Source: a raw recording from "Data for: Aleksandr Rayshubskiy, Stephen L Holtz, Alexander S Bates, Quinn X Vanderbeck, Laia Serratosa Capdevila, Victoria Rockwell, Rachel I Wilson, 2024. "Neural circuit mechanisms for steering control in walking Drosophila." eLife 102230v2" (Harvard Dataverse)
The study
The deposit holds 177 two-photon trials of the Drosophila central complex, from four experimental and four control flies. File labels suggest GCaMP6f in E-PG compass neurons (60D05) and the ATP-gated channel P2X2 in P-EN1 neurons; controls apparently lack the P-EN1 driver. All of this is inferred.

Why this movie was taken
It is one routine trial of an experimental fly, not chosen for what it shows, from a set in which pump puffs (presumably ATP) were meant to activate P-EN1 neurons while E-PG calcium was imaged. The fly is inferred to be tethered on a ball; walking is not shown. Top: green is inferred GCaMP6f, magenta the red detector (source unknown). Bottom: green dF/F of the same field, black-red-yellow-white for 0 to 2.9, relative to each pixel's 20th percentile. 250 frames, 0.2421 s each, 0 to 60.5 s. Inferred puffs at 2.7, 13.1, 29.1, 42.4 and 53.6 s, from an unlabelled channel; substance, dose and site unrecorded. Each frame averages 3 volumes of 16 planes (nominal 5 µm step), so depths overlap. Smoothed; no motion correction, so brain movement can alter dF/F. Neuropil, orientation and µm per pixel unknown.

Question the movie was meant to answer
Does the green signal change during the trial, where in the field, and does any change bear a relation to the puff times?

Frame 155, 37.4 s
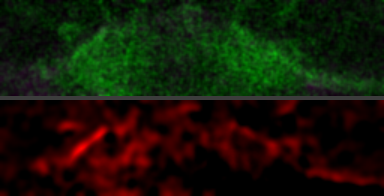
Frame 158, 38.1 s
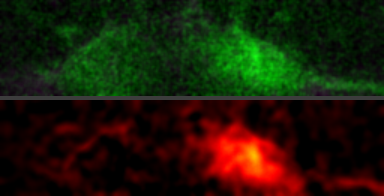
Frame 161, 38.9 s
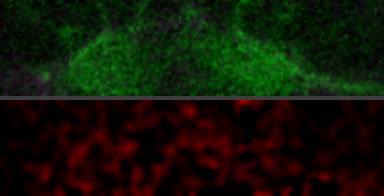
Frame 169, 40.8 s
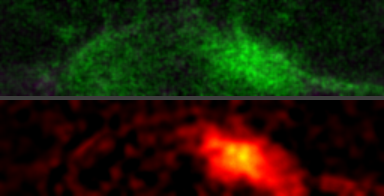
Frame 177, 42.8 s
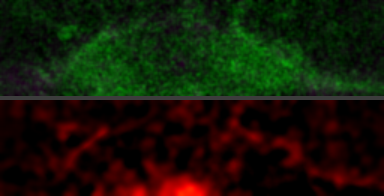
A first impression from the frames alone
The opposite lobe is recruited only later in the trial, after puffs 3 to 5. Frames: for the first 34 s the opposite lobe hardly activates apart from a faint rise near 14 to 16 s after puff 2. It then rises weakly at 34.4 to 36 s after puff 3, strongly at 44.5 to 44.7 s after puff 4, weakly again at 48 to 49 s, and strongly at 56.9 s after puff 5. The strong events follow the puffs by about 2 to 3 s. Inference: repeated displacement may loosen or re-map the preferred position, or the fly may have begun turning consistently one way after a puff. This growing recruitment is separate from the direct midline response.

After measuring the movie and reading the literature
Compass activity visits opposite side late in trial
In one trial the patch of activity in a fly's brain compass visited the other side of the ring more strongly after each successive puff, but none of four other puffed trials showed a clear rise of that kind, so ordinary wandering of the compass signal is the likelier account, although walking was not available to test it.

The source paper's Methods identify this experiment as imaging of E-PG dendrites in the ellipsoid body, with ATP puffed onto PEN1 dendrites in the protocerebral bridge. In fly 23 the lower arc of the ring is cut off by the field.

Two tests that the interpretation needs cannot be run: there is no ball rotation, and no other puffed trial of fly 23. One test favours growth. In this trial the opposite-lobe maximum rises with each of five puffs (0.08, 0.11, 0.26, 0.43, 0.54; exact p = 0.008, chosen after seeing the data).

The observation is therefore sound. The left lobe stays at or below 0.17 for 29 s, then shows weak episodes at 34.4-36.1 s and 47.5-48.9 s and two strong ones peaking at 44.3 s (0.63) and 56.7 s (0.71), 1.9 and 3.1 s after puffs 4 and 5. They are visible in raw green, survive two registrations, and occur with little lateral shift. Depth averaging and unmeasured axial movement remain a small doubt.

The pattern does not carry over. Of four other puffed trials, none shows a clear rise with puff number. Fly 22 trial 12 and fly 17 trial 24 go the other way, the latter with its only large opposite-side event after the first puff. Fly 22 trial 2 has a weak late event that leans towards growth. The control without the PEN1 driver has visits early and late. The no-puff trial of fly 23 has no bump on either side and decides nothing.

What is seen is activity that leaves the right lobe, appears at the lower midline within a second of all five puffs, and then turns up on the right, the left, or both in succession. Strong left and right activity never overlap here (0 frames; 7.7 expected; p = 0.035), and the two sides are significantly anticorrelated in four of six movies. This fits one heading bump moving round a ring, better than recruitment of another population. Meanwhile right-lobe activity falls from 0.83 to 0.15 on average, so bump strength or behavioural state may also have changed.

The paper already reports bump jumps, variable-delay compensatory turns, return in 40% of trials, and spontaneous bump motion, including coincidental jumps in controls. It is the nearest known work; what remains new is the order of visits in one trial. Since the paper counts about 87 puffs per fly, many probably came before trial 11, which weakens any special role for the third puff (inference).

I commit to ordinary bump motion, including failed or indirect return, at about 80%. The reader's suggestion of turning fits but is untested. Progressive loosening of position stays at about 5%: one trial of five, with two strong events.

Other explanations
(1) Growth with puff number through loosening or re-mapping (about 6%). For: rho 1.00 over 5 puffs in this trial (p = 0.008, post hoc); right-lobe maxima fall 1.95, 1.85, 1.12, 0.61, 0.31 by interval; fly22 t02 unregistered maxima rise over puffs 3-5. Against: 0 of 4 other puffed movies show a clear rise, 2 of 4 fall; the paper states about 87 puffs per fly, so many probably came before trial 11 (inference).
(2) Weaker bump, change in walking state, or different goal late in the trial: not exclusive of the best explanation, and a likely contributor (about 40%). For: frames with no ROI above 0.2 rise from 2% and 18% to 35% and 32%. Untested: no walking; the bump could be in the cut-off arc. As the sole cause, without bump motion, about 5%.
(3) Brain movement, focal shift or projection (about 4%). For: shifts up to 6 px and edge-shaped dF/F marks; depths are averaged and z movement cannot be measured. Against: survives two registrations; small lateral shift at both strong events; lobe-filling, with the right lobe lower.
(4) Direct second response to ATP (about 5%). For: the two strong events are at 1.9 and 3.1 s. Against: no comparable event after puffs 1-3; the control, with no PEN1 driver, has left visits of up to 0.55, although many of those also fall near puffs, since 8 were given.

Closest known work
PMC12279373 (opened; source paper) is the nearest: same preparation, PEN1-evoked bump jump, return or non-return, spontaneous motion. Left as new: only the order of opposite-side visits within this one trial, which did not repeat clearly. PMC12321575 (opened, passages): E-PG bump amplitude and cue-dependent remapping over minutes; bears on the re-mapping rival, but with cue conflict, not PEN1 puffs. PMC10881393 (opened, passages): E-PG bump tracks heading and is compared with a goal; virtual rotations, not ATP. PMC5440168 (abstract only, not opened): P-EN neurons encode angular velocity and move the bump. Green et al. 2017 and 2019, cited by the source for PEN1-evoked jumps and turns, were not found in the searches and not read.

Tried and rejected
Lateral movement, bleaching and saturation as causes. Midline spread: accounts for the inner-edge rises at 29.5-30.0, 42.9-43.1 and 54.2-54.7 s, not the peaks at 44.3 and 56.7 s. Growth in other movies: tested in 4 puffed movies with registration, not found as a clear trend. Measurements against my reading: rho 1.00, p = 0.008 in this trial; left-right anticorrelation not significant in fly22 t02; zero co-activity is significant in only 2 of 6 movies (this one and the control), because the events are few elsewhere; fly23 no-puff trial shows no left visits (uninformative, no bump); late clustering unexplained. Could processing produce it? Three-volume averaging (0.24 s) limits order to about one frame, depth averaging and the cut lower arc hide part of the path, and per-pixel F0 in a trial with much right-lobe activity scales right and left differently, so sizes of left and right are not comparable; the left events are nevertheless present in the raw green panel (frames 184, 235). The display excerpt was not the cause: all 250 frames were measured. ROI boxes for other flies were placed by eye.

